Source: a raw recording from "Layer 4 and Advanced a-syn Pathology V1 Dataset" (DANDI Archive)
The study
Alpha-synuclein preformed fibrils, which seed Lewy-like aggregates, were injected into mouse primary visual cortex (V1), and neuronal calcium was imaged there in vivo, in layer 4 (3-6 months after injection) and at an advanced stage (11-13 months).

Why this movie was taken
It is one of many recordings in the advanced-stage set, not chosen for its content. Live Thy1-jRGECO1a mouse 1235, 13 months after injection; fibril or control is not stated. Two-photon imaging of jRGECO1a, a red calcium indicator in excitatory neurons that brightens when they fire; it does not label aggregates. The run is labelled DG, read as drifting gratings; stimulus times are not stored. Left: fluorescence, fixed contrast. Right: dF/F of the same field against each pixel's 30th percentile in this clip, 0% (black) to +17% (white); fine speckle is noise, embossed edges are tissue motion. Raw frames 320-919 of 1500 at 10 Hz, 4 averaged per frame (0.4 s), 0-59.6 s, 150 frames; rigidly aligned (largest shift 4 px), smoothed in time and space, so brief events are blurred. Bleaching not corrected. Scale and depth not given; the picture may be rotated or mirrored.

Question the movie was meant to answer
What calcium activity, if any, is seen in this V1 field during a visual stimulation run, where and when?

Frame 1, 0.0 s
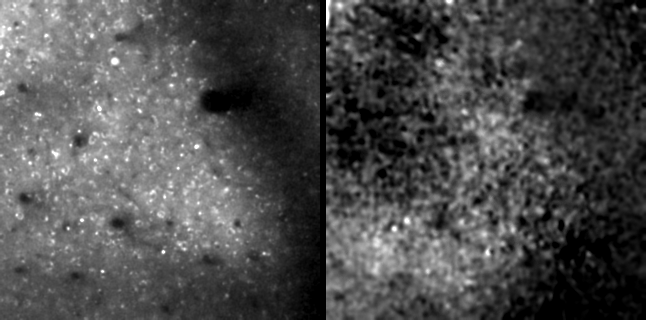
This is excitatory circuitry in the visual cortex of a living, aged mouse. Neurons carrying jRGECO1a fire, calcium enters through voltage-gated channels, and the indicator brightens within a fraction of a second, then fades as calcium is pumped out; in Thy1-jRGECO1a cells of mouse V1 the signal halves in about 0.1-0.2 s after a grating response [PMC6181368]. In healthy V1, drifting gratings drive sparse subsets of orientation-tuned cells, while the surrounding neuropil of dendrites and axons gives a population signal that is more reliable from trial to trial than neighbouring somata [PMC5519560]. The run probes how much of that activity is present 13 months after injection; neither fibril exposure nor aggregates can be read from this image.

The tissue holds small ring-like profiles, probably somata with indicator excluded from the nucleus, among dense puncta. Some steady puncta may be indicator trapped in lysosomes, known for jRGECO1a [PMC4846379], or age-related lipofuscin, so brightness alone does not mean firing. Blood vessels exclude the indicator and appear as dark gaps, the largest beside a broad shadowed zone where activity would be hard to detect.

At this moment the field is mostly quiet at cell scale. Two neighbouring compact spots stand above their baseline, but each lies on a very bright punctum, where a slight refocus alone would raise the signal. A diffuse elevation spans the lower-left and central neuropil, which could be shared input, but a slight focal shift or bleaching could also produce it.

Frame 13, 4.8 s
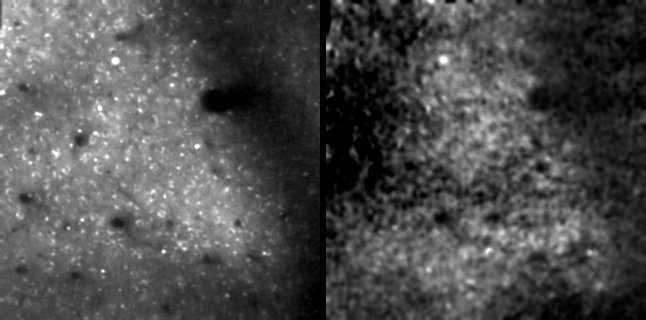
The lower-left neuropil fires two brief population responses in this interval. The first peaks at 0.4-0.8 s, near 18% above baseline in the lower-left corner, and has largely subsided by 2.4 s; the second climbs from 3.2 s, adds about 5% there by 4.0 s and is gone by 4.8-5 s. Both are quickest and strongest at the lower-left corner, and the second also lifts most of the field by 1-2%. That speed fits shared volleys of synaptic input and spiking, summed over many fine dendrites and axons and then cleared as calcium is pumped out. Two similar rises about 4 s apart hint at an external drive, though a short focal shift remains possible for either one.

The two neighbouring spots fade over roughly 3 s and are nearly gone by 4.0 s. Both sit on very bright steady puncta, so slow refocusing of trapped indicator explains their shared decline more simply than two co-active cells.

The very bright round body in the upper field stays above its baseline from about 1.6 s to now. This could be sustained firing in an indicator-rich cell, but a bright, compact object is also sensitive to slight focus changes. Most other ring-like somata show no clear transient, so detectable cellular activity remains sparse.

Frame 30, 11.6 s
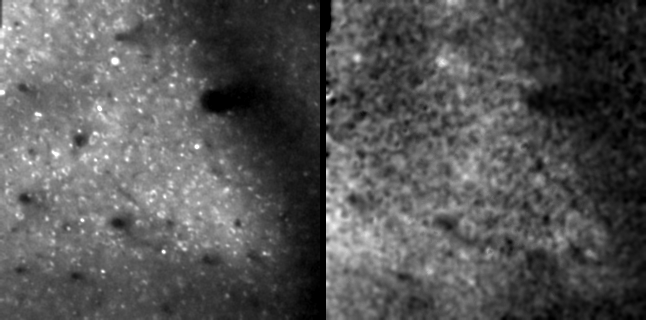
The left-side neuropil responds again, at 8.0-8.4 s, and begins a larger response at 11.6 s. In the lower-left corner the signal climbs from about 3% to 8% above baseline between 7.2 and 8.4 s and is back near 3% by 9.6 s; most of the field rises with it by 1-2%. With the rises at 0.4 and 4.0 s, this makes three about 4 s apart and a fourth starting on time, a regularity that fits repeated visual stimulation better than chance movement. A smaller rise at 10.4 s falls outside that timing and comes with embossed outlines, so brain movement may contribute to it.

The mid-left neuropil is the lowest part of the field from 4.8 to 7.2 s, but only about 1-2% below baseline at its edge. Vessel and cell outlines run through it at 7.2 and 10.4 s, so tissue movement probably contributes to its slow changes.

The bright round body stays elevated through 10.4 s, then weakens as the left neuropil brightens; sustained firing or a small focal shift could both do this. A small spot near the lower-right edge stands out from 6.0 to 9.2 s and then fades, but it lies on a steady bright punctum. Another appears in the upper left at 11.6 s, where no bright punctum lies, and is the better candidate for a cellular event. Most ring-like somata still show no distinct transient.

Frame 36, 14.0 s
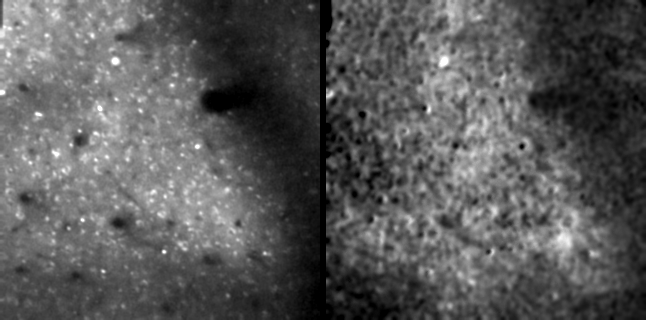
The left-side neuropil reaches the peak of its fourth response at 12.0 s, again about 4 s after the last. The upper-left, mid-left and lower-left neuropil gain roughly 4-5% within 0.8 s, and the average across the field is the highest so far, with a smaller gain in the centre and almost none at the lower right. The lower-left corner then drops from about 12% to 4% above baseline by 13.6 s; the mid-left fades but stays 4-6% above its baseline. Rapid rise and fall in this order fit a shared volley and calcium clearance.

Meanwhile a central band and a lower-right patch rise, the latter from about 7% to 10%, by 13.6 s. Activity could be passing between neuronal populations, but the puncta smear between 12.4 and 13.6 s, so the brain was moving, and a tilt or depth shift would also dim one side and brighten the other. I would not read this as a travelling wave.

The small upper-left spot peaks at 12.0-12.4 s and is gone by 12.8 s. It is soma-sized, has no dark partner and peaks with the neuropil, which suits a short burst of spikes in one cell, although its loss coincides with the movement. The bright round body stands out at 12.0-12.4 s, weakens, then returns by 13.6 s, so it follows neither the left neuropil nor the spot.

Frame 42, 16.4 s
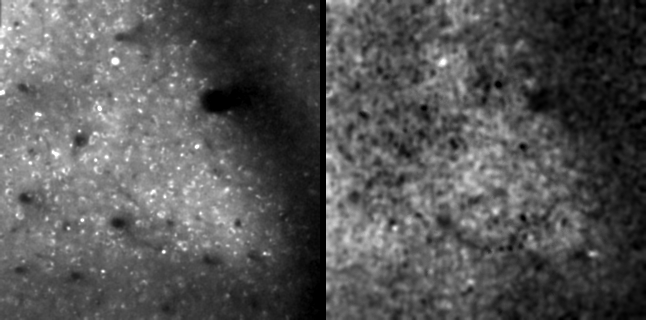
The left neuropil responds a fifth time, peaking at 16.4 s, while the lower-right and central activity dies down. The lower-left corner climbs from about 4-5% to 10% above baseline between 15.2 and 16.4 s. The peaks at 0.4, 4.0, 8.4, 12.0 and 16.4 s keep a cycle of about 4 s. Other grating runs in this dataset share this cycle and the spontaneous runs checked do not, so the gratings are very probably driving it; which stimulus event starts each response is unknown.

The lower-right neuropil behaves differently: its patch peaks around 14.0-14.4 s, outside that timing, weakens at 14.8 s and has largely merged with its surroundings by 15.2 s. A second-scale fall fits calcium clearing after shared activity, but the tissue is still settling from the earlier movement, and a small tilt or depth shift could add to it. The central band also weakens after 14.8 s.

A compact spot near the lower-right edge emerges at 14.4 s, stands out from 14.8 to 16.0 s and then dims, where the 6.0-9.2 s spot lay. It coincides with a steady bright punctum, so refocusing is the simpler reading. A lower-left spot persists from 14.8 s beside a dark partner, favouring displacement. The bright round body nearly loses its excess by 15.2-15.6 s, then partly regains it. Most somata show no clear transient.

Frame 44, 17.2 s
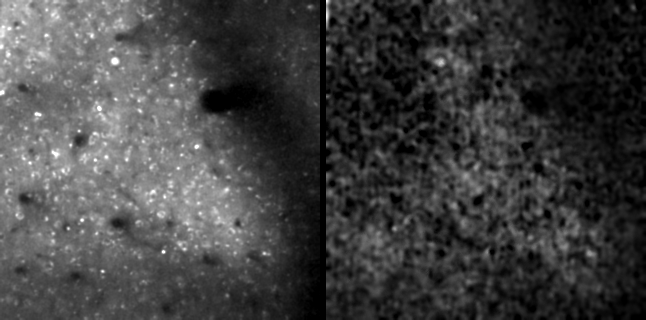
The neuropil loses its raised signal across nearly the whole indicator-rich field as the 16.4 s response ends, slightly by 16.8 s and more steeply by 17.2 s. The lower-left neuropil, which responded most, falls furthest, from about 10% to 4-5% above baseline in its corner; the mid- and upper-left drop by about 4% to around 2%, and the centre and lower right keep a modest excess. Unlike the earlier opposite changes, this fall has the same sign almost everywhere. A tilt alone explains that less well, and it fits calcium being cleared after shared population activity ends. The fall also carries the centre down, which had been raised since about 12 s, so a whole-field depth shift may add to it: a bright strip at the upper-left edge at 17.2 s suggests the brain also shifted sideways.

The lower-right spot dims with the neuropil, as does the lower-left spot, so neither shows an independent time course here. The bright round body also weakens but remains above its surroundings. No soma shows a clear new transient, so this interval gives no evidence of a distinct cellular response.

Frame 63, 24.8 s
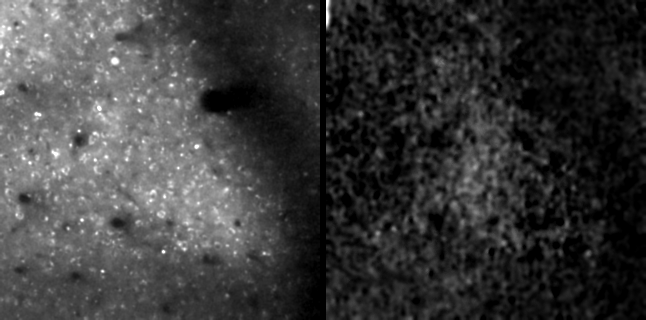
The left neuropil keeps to its 4 s cycle, with a clear response at 20.4 s and a weaker one at 24.0 s. In the lower-left corner the signal climbs from about 2-3% to 8.5% above baseline by 20.4 s and is lost by 21.6 s; most of the indicator-rich tissue rises with it, and embossing is slight at the peak, so sideways movement explains it poorly. The 24.0 s response adds only about 3% in the same corner. Size varying from cycle to cycle is what direction-tuned input, adaptation or changing arousal would give, but the movie cannot separate these.

The mid-left neuropil is lowest at 19.2-19.6 s, partly recovers by 20.4-20.8 s, falls again around 22.4 s and recovers in part by 24.0 s. The first dip comes with embossed cell outlines, so movement contributes. The second has little embossing, leaving lower local activity, a depth shift or, as a guess, shading by a dilating overlying vessel.

The lower-right patch, raised again at 18.4 s, is lost. A central elevation outlasts these swings, so it could be sustained input, but focal drift or uncorrected bleaching could produce it too. Lower-left spots flare with the 19.6 s movement and weaken afterwards, favouring displacement. The bright round body fades into its surroundings, and no soma shows a convincing transient.

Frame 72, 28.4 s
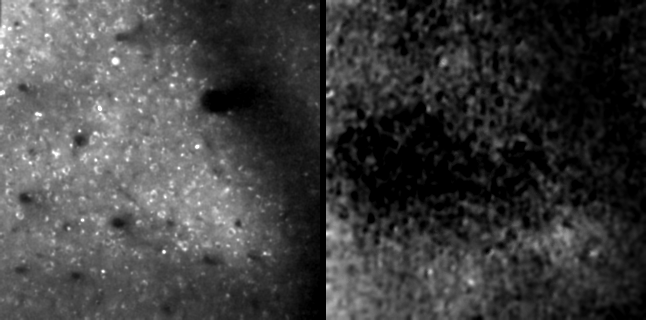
The far lower-left neuropil gives a strong response on the 4 s cycle: within 0.8 s its corner goes from about 1% to 11% above baseline, peaking at 28.4 s, and the upper left rises by about 2% with it. That abrupt rise fits a stimulus-driven volley. It is laid over a slower change, in which the lower-central neuropil builds from 26.4 s and the lower-right patch joins at 28.0 s; growing population input, perhaps with arousal, could do this, but it overlaps motion.

The mid-left and central neuropil dim meanwhile. The central elevation fades by 26.0-26.4 s, too fast for bleaching. The dimming begins in the mid-left by 26.0-26.4 s, before obvious embossing, deepens at 27.2 s as cell outlines appear, and by 28.4 s is a band retreating from the left edge; even here the mid-left gains 1-2% with the 28.4 s response. Reduced activity is possible, but movement in depth or shading by an overlying vessel (still a guess) seems at least as likely.

Two compact lower spots persist from 27.2 s, and the lower-right spot returns at 28.0 s. Refocused steady puncta remain the likeliest source; no ring-like soma shows a clear transient.

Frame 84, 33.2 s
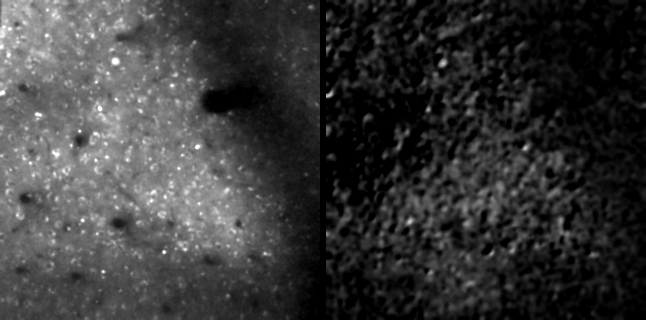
The left neuropil clears the calcium of its 28.4 s response, then fires again on time at 32.4 s. The lower-left elevation is mostly gone by 29.2 s and fully by 30.0 s, when the low region covers most of the left side, about 2-3% below baseline in the mid-left. With little embossing at 30.0-30.8 s, sideways motion explains this trough poorly. Lower activity, a depth shift or vessel shading all remain possible.

The lower-right patch holds at about 6% from 28.4 through 32.4 s, across the left side's fall and next rise, so the lower neuropil is not acting as one unit. Its persistence through the calm frames makes it a candidate for sustained local input, though slow focal drift could also preserve it.

Most of the indicator-rich neuropil rises by 32.4 s, strongest again in the lower-left corner, which gains about 8% in 0.8 s, and falls by 33.2 s, leaving a modest central excess. Similar embossing spans 31.6-33.2 s, so a steady displacement does not explain this rise and fall, and its place on the 4 s cycle favours a stimulus-driven volley. Spots with dark partners, including one in the lower centre, look displaced; no soma shows a clear transient.

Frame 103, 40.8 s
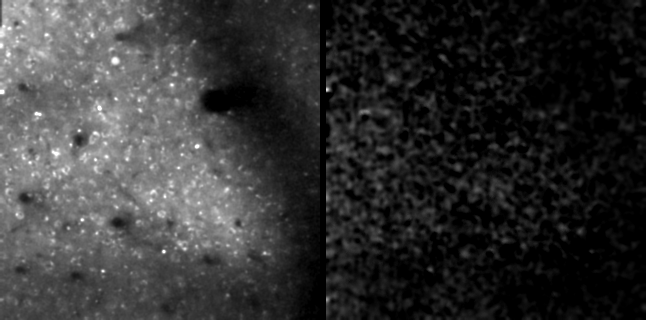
The neuropil gives three rises here, two of them on the 4 s cycle, and settles to its quietest level so far in between. The rise that peaks at 34.0 s is off the cycle: the upper- and mid-left neuropil gain about 3-4% within 0.8 s while the lower-central neuropil dims, so it is less broad than the 32.4 s response. Fine vertical striping at 34.0-34.4 s and embossing at 35.6 s point to movement or scan misalignment, so I would not count it as a secure neural event.

The lower-left corner then responds on time at 36.4 s and 40.4 s, by about 5% and 4%, each time with a smaller rise over much of the field and a fall within about 0.8 s. The second comes from an almost flat field with little embossing, which makes it a clean example of a volley and calcium clearance.

Between them the decline is uneven. The mid-left is low by 35.6 s, a central band remains raised at 36.8 s, and almost everything is near baseline by 38.4-38.8 s; weaker background activity, bleaching or a depth change is possible. The bright round body's excess is lost by 36.8 s. A mid-left spot persists but overlies steady bright puncta and changes shape, favouring displacement. No soma shows a clear transient.

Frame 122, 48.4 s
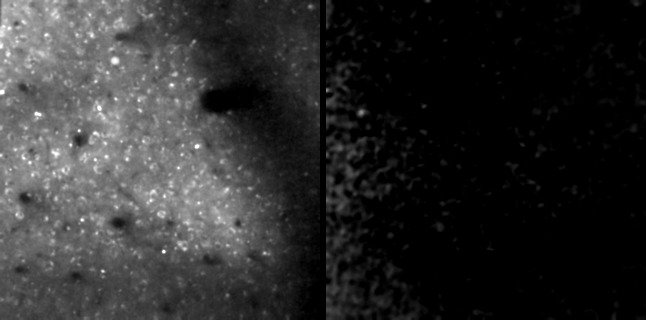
The left neuropil responds at 44.4 and 48.4 s, still on the 4 s cycle, while the rest of the field sinks to its lowest level so far. At 44.4 s the lower-left corner gains about 5% in 0.8 s, with a smaller rise along the left edge, and is back down by 45.2 s. At 48.4 s it gains about 4%, now confined to the left edge and lower left. Slanted embossing at 44.4-44.8 s shows some movement, but both rises keep the timing, place and speed of the earlier ones, so stimulus-driven population activity is the better reading; the responding area has narrowed.

The lower neuropil loses its faint excess by 42.0 s, the central band follows by 43.2 s, and by 46.0-47.2 s almost the whole field is about 2% below baseline. The shadowed zone by the large vessel drifts down too over the run, so uncorrected bleaching or focal drift probably contributes to this slow trend, and weaker shared input need not be invoked.

The mid-left spot becomes compact and persists through the 46.0-47.2 s trough, so it does not simply follow the neuropil. It overlies bright steady puncta, so a small lasting displacement is likelier than sustained calcium. No ring-like soma shows a clear transient.

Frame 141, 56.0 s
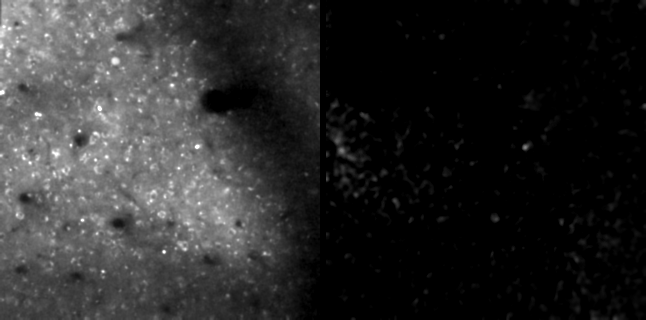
The left neuropil still responds on the 4 s cycle, but weakly, while most of the field stays at or below baseline. The 48.4 s response is lost by 49.6 s, a fall that fits calcium clearing after a brief volley. The next peaks at 52.4 s, adding only about 2-3% in the lower-left corner and about 1% in the mid-left. Smaller responses could reflect adaptation, a non-preferred direction or lower arousal; bleaching alone should not shrink a fractional change this much.

Outside that rhythm, a mid-left elevation within about 1% of baseline spreads faintly toward the centre by 53.6 s, then shrinks to the left edge by 56.0 s; changes so small could come from slight tilt or depth movement. The lower-central neuropil and a band to its right brighten around 50.8 s, by about 3-4%, off the cycle and where the left side does not respond. This could be local population input, but it happens once and a tilt could mimic it.

The mid-left spot persists through 54.8 s and largely fades by 56.0 s, so its displacement was not permanent. A compact spot right of centre, faint at 53.6 s, stands out at 56.0 s. It lies on a steady bright punctum, making refocusing likelier than firing. No ring-like soma shows a convincing transient.

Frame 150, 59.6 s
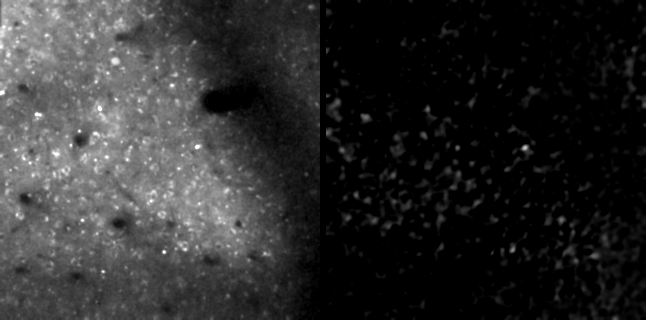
The left neuropil's 4 s response has almost disappeared by the end of the clip: at 56.8 s the lower-left corner gains only about 1%. The mid-left keeps a weak local signal, also within about 1% of baseline, that strengthens by 56.8-57.2 s, contracts to a small core at 57.6 s, spreads toward the centre at 58.4 s, and fades by 59.6 s. The first swing is on the cycle and the second is not. There is little embossing, but changes this small could come from a slight tilt or depth shift as easily as from local input. The wider graininess at 59.6 s reaches the dark shadowed zone, so it is probably noise, less smoothed at the clip's end, rather than recruitment of more neurons.

The compact spot right of centre persists throughout, independently of the left neuropil. It lies on a steady bright punctum and changes shape, which favours displacement over firing.

Across the minute, the main activity is a neuropil response that returns every 4.0 s, strongest in the lower left, as expected if the stimulus paces it. Only the upper-left spot at 12.0-12.4 s resembles a responding soma. That may reflect detection limits, and does not establish silent neurons or fibril damage.

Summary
Excitatory V1 neurons carrying jRGECO1a brighten when spikes admit calcium and dim as it is cleared. Their dendrites and axons sum into a neuropil signal, which can report population activity even when few somata respond. Here the left-side neuropil, most of all its lower-left corner, brightened every 4.0 s: at 0.4, 4.0, 8.4, 12.0, 16.4, 20.4, 24.0, 28.4, 32.4, 36.4, 40.4, 44.4, 48.4, 52.4 and, barely, 56.8 s. Each response rose within about 0.8 s and fell within about a second. It added roughly 5% in that corner early on, about 8-10% at 28.4 and 32.4 s, and then shrank to 4-5% and finally 1%. Other changes kept different time: the centre and lower right rose at 13-15 s during motion, the lower right stayed raised from 28.4 to 32.4 s, the upper and mid-left rose at 34.0 s with striping, and the lower centre brightened at 50.8 s. A slow field-wide decline, shared by the shadowed zone, probably includes bleaching or focal drift. Many compact spots were steady bright puncta moving slightly; a soma-sized spot in the upper left at 12.0-12.4 s is the one plausible cell.

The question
The movie largely answers this: V1 neuropil shows a weak population response paced every 4.0 s, greatest at the lower left and smaller over much of the rest. Four grating runs from three mice in this dataset share that 4.0 s cycle, at nearly the same point of the recording clock, and two spontaneous runs do not, so it is very probably driven by the gratings. Stray screen light is unlikely, since the signal is regional and the large vessel does not follow it. Brain movement is a weak explanation, since shifts do not follow the cycle consistently and the brightness of local puncta hardly changes with it. Stimulus-locked blood flow or depth movement is not fully excluded. Without stimulus times, onset and direction cannot be assigned, and neither group nor pathology can be inferred.

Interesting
1. The response is strongest in one corner and fades towards the other side. That corner may lie nearest the cortex mapping the stimulated part of visual space, or hold more visually driven input. Confidence in the rhythm is high, and low in the reason for its place. A retinotopic map, stimulus times and a calcium-insensitive reference fluorophore would test this.

2. The response roughly doubles at 28.4 and 32.4 s and nearly vanishes by 56.8 s. Direction-tuned neuropil, adaptation or arousal could each do this. Confidence in the size change is moderate. Aligning cycles to grating direction, with pupil and running records, would separate them.

3. Somata barely respond while neuropil does. Neuropil responses to gratings are more reliable than those of neighbouring cells in healthy mouse V1 [PMC5519560], and steady puncta, perhaps indicator in lysosomes [PMC4846379] or lipofuscin, can hide weak somatic signals. The same mouse's spontaneous run at 11 months shows many compact, soma-sized transients, but in a different-looking field, so this is not evidence of loss. Confidence is low. Imaging the same cells across ages, with LAMP1 and phospho-synuclein staining afterwards, would tell.

